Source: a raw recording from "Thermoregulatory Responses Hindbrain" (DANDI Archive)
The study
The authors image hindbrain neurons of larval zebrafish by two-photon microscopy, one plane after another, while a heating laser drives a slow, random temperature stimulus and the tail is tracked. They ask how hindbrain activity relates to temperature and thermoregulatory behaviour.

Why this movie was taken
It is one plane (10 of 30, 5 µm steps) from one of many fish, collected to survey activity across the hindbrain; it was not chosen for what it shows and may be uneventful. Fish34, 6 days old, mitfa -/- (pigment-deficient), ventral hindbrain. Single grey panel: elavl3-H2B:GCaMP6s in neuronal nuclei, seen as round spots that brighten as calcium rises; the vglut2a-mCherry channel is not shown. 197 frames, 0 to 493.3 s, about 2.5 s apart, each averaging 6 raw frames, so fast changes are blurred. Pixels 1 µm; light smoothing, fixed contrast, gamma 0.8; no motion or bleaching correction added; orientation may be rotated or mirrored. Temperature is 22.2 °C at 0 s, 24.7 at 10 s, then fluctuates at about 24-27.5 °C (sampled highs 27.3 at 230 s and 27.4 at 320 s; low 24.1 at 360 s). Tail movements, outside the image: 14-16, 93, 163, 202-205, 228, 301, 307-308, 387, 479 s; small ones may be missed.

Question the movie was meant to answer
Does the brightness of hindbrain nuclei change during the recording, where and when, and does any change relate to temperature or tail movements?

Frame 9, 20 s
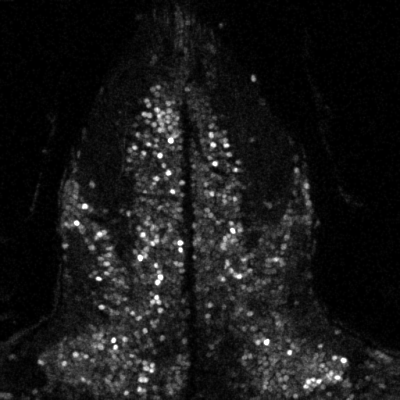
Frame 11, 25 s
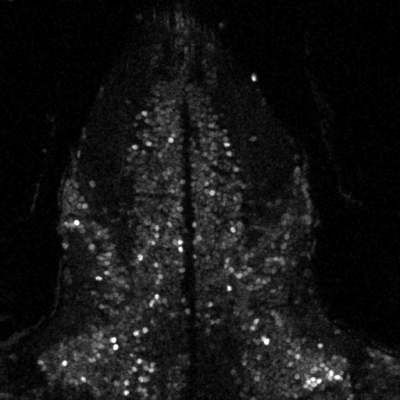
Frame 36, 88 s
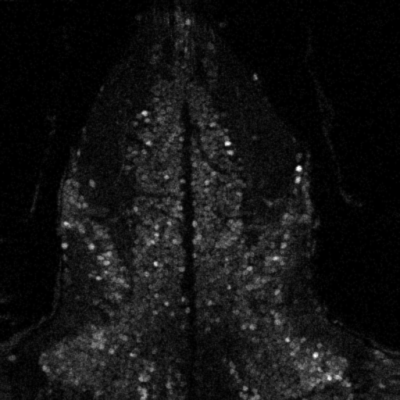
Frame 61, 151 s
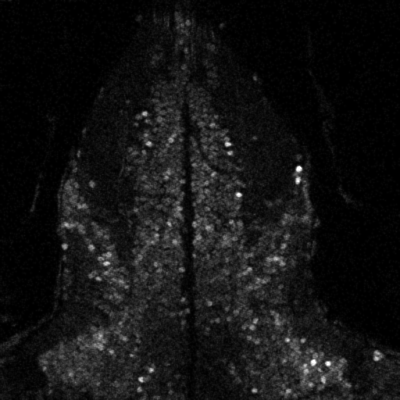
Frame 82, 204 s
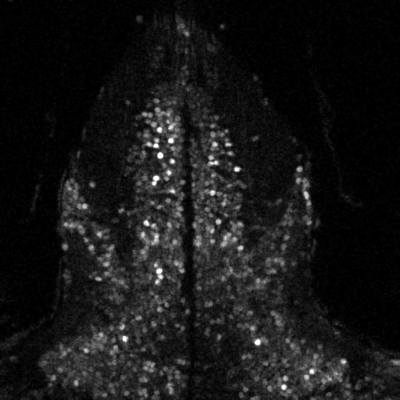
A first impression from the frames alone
Delayed midline pair answers only some swims, regardless of wave size. Seen: the same two nuclei are bright at 20-25, 169, 312 and 486 s. They are not bright at comparable delays after other swims in the sampled frames (98, 211, 393 s; also 239 s). They responded after the middling 163 s wave yet not conspicuously after the much larger 202-205 s wave. Inference: they follow bout type, turn direction or outcome rather than vigour, and their lateness suggests a report of a finished action rather than a command.

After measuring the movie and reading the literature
Midline neuron pair responds unevenly to swims
Two neighbouring nerve cells beside the midline of one young fish's hindbrain lit up strongly, and later than most of the brain, after four of eight swimming episodes and only faintly after the other four, but what sets the strong episodes apart could not be tested because the movie does not show the tail.

The deciding test could not be run: the movie carries swim times but not tail direction, strength or form. What follows concerns one pair of nuclei, in one plane of one fish, over eight swim episodes.

Many hindbrain neurons fire with swimming. This pair, beside the midline, rises about 4.4-4.8 (in units of baseline) after four of eight episodes (15, 163, 307, 479 s) and 0.3-1.7 after the other four. The strong values are clipped by the display, so the contrast is a minimum. The split was noticed in the pair itself; 14 of 391 active nuclei, pair included, show the same complete separation, and the lower nucleus shows it most cleanly. The first reader missed the small responses and the long aftermath of the first swim, to about 65 s.

'Regardless of wave size' goes too far. Pair and population rank together (Spearman 0.71-0.83), and 60% of active nuclei follow the wave less closely. What stands is one inversion: the modest 163 s wave evoked a large response, the large 203 s wave a small one. Tissue shift and haze do not explain it. A twofold preference of this sort is found in 29 of 391 active nuclei.

The lateness holds. Both nuclei reach half-rise after the population in 8 of 8 episodes, by 0.8-5 s, and peak 1-3 frames late. It is shared with a minority (all lags late in 11 of 135 nuclei). Cells that rise late are poor candidates for starting a bout. Whether they report a finished action, accumulate drive or simply have slower nuclear calcium is untested.

Bout side is a candidate cause: the right-left balance of the population follows pair strength (r 0.82), matched by 8 of 389 other active nuclei. But there are only eight episodes and nucleus-level tests at 163 and 203 s are not significant. Episode temperature also correlates (Spearman -0.71, uncorrected). An opposite-side rostral string first seemed to share the selectivity, but it fires before the 387 s swim and the match weakens with wider windows.

No other movie gives a demonstrated match. Fish21 has midline nuclei, 9 of 20, that prefer a small wave to a large one, but they are bilateral and more continuous.

Known work already has turn neurons whose calcium peaks about 2 s after a turn and decays over 5-10 s (PMC4841782) and turn-graded medial hindbrain cells (PMC3752323). This is a probable further case of a known kind. The record contains no such result, and no source paper was found.

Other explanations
1. Vigour or duration plus slow integration, about 30%: population smoothed with a ~7.5 s decay predicts the pair at r 0.79; Spearman with wave 0.71-0.83. Against: 163 vs 203 s. Tail vigour unmeasured.
2. Arousal or other state cell (e.g. raphe-like), about 15%: outlasting activity to ~65 s after the first swim. No marker.
3. Eye movement cells near the midline, about 5%: eyes not recorded; pair quiet between most swims.
4. Temperature, about 3%: trace r 0.27. Across episodes temperature Spearman -0.71 (p 0.047), slope -0.62 (p 0.10), n = 8, uncorrected; this goes against my reading but relies on 10 s samples.
5. Motion, focus or display artefact, about 2%.

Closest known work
Nearest: PMC4841782 (opened). Turn-direction neurons; ipsilateral ARTR calcium peaks about 2 s after a turn and decays over 5-10 s; rhombomere 4-6 and inferior olive signals also listed. Same: late, outlasting, bout-selective calcium. Different: large clusters, direction measured.
PMC3752323 (opened): ventromedial spinal projection neurons, silent for contralateral turns, graded for ipsilateral, also in spontaneous swims. Same: medial ventral hindbrain, some swims only. Different: identified cells, passages read report no delay.
PMC6134141 (opened): medial engrailed1b glycinergic stripe, well locked to swims. Different: described as following bouts generally.
PMC10166860 (opened): rhombomere 1 heading integrator, probably fed by efference copy. Different place and dynamics.
PMC4978520 (not opened): left/right choice circuit.
Left as new: only the description of one late pair with a 163 vs 203 s inversion.

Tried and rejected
'Regardless of wave size': rejected as general; 2 of 8 episodes depart. 'No response' after other swims: rejected. Opposite-side rostral string as partner with the same selectivity, which I first favoured (r 0.90-0.99): narrowed after testing, because the string fires 2.9-5.1 around 387 s, mostly at 383 s before the swim, where the pair gives 1.2. With wide windows its r falls to 0.80-0.90, full-trace r 0.28-0.34, and only 1 of 389 other active nuclei exceeds 0.9; a convolved string predicts the pair less well (0.62) than the convolved population (0.79). My first view that onset was not late: overturned by half-rise times. Mirror pair in this plane: only (198,243), weak, best at 203 s. Temperature: weak. Motion/focus: rejected. Activity more than 27 s after a swim: frames 19-21 and 24-26, after the first swim only.

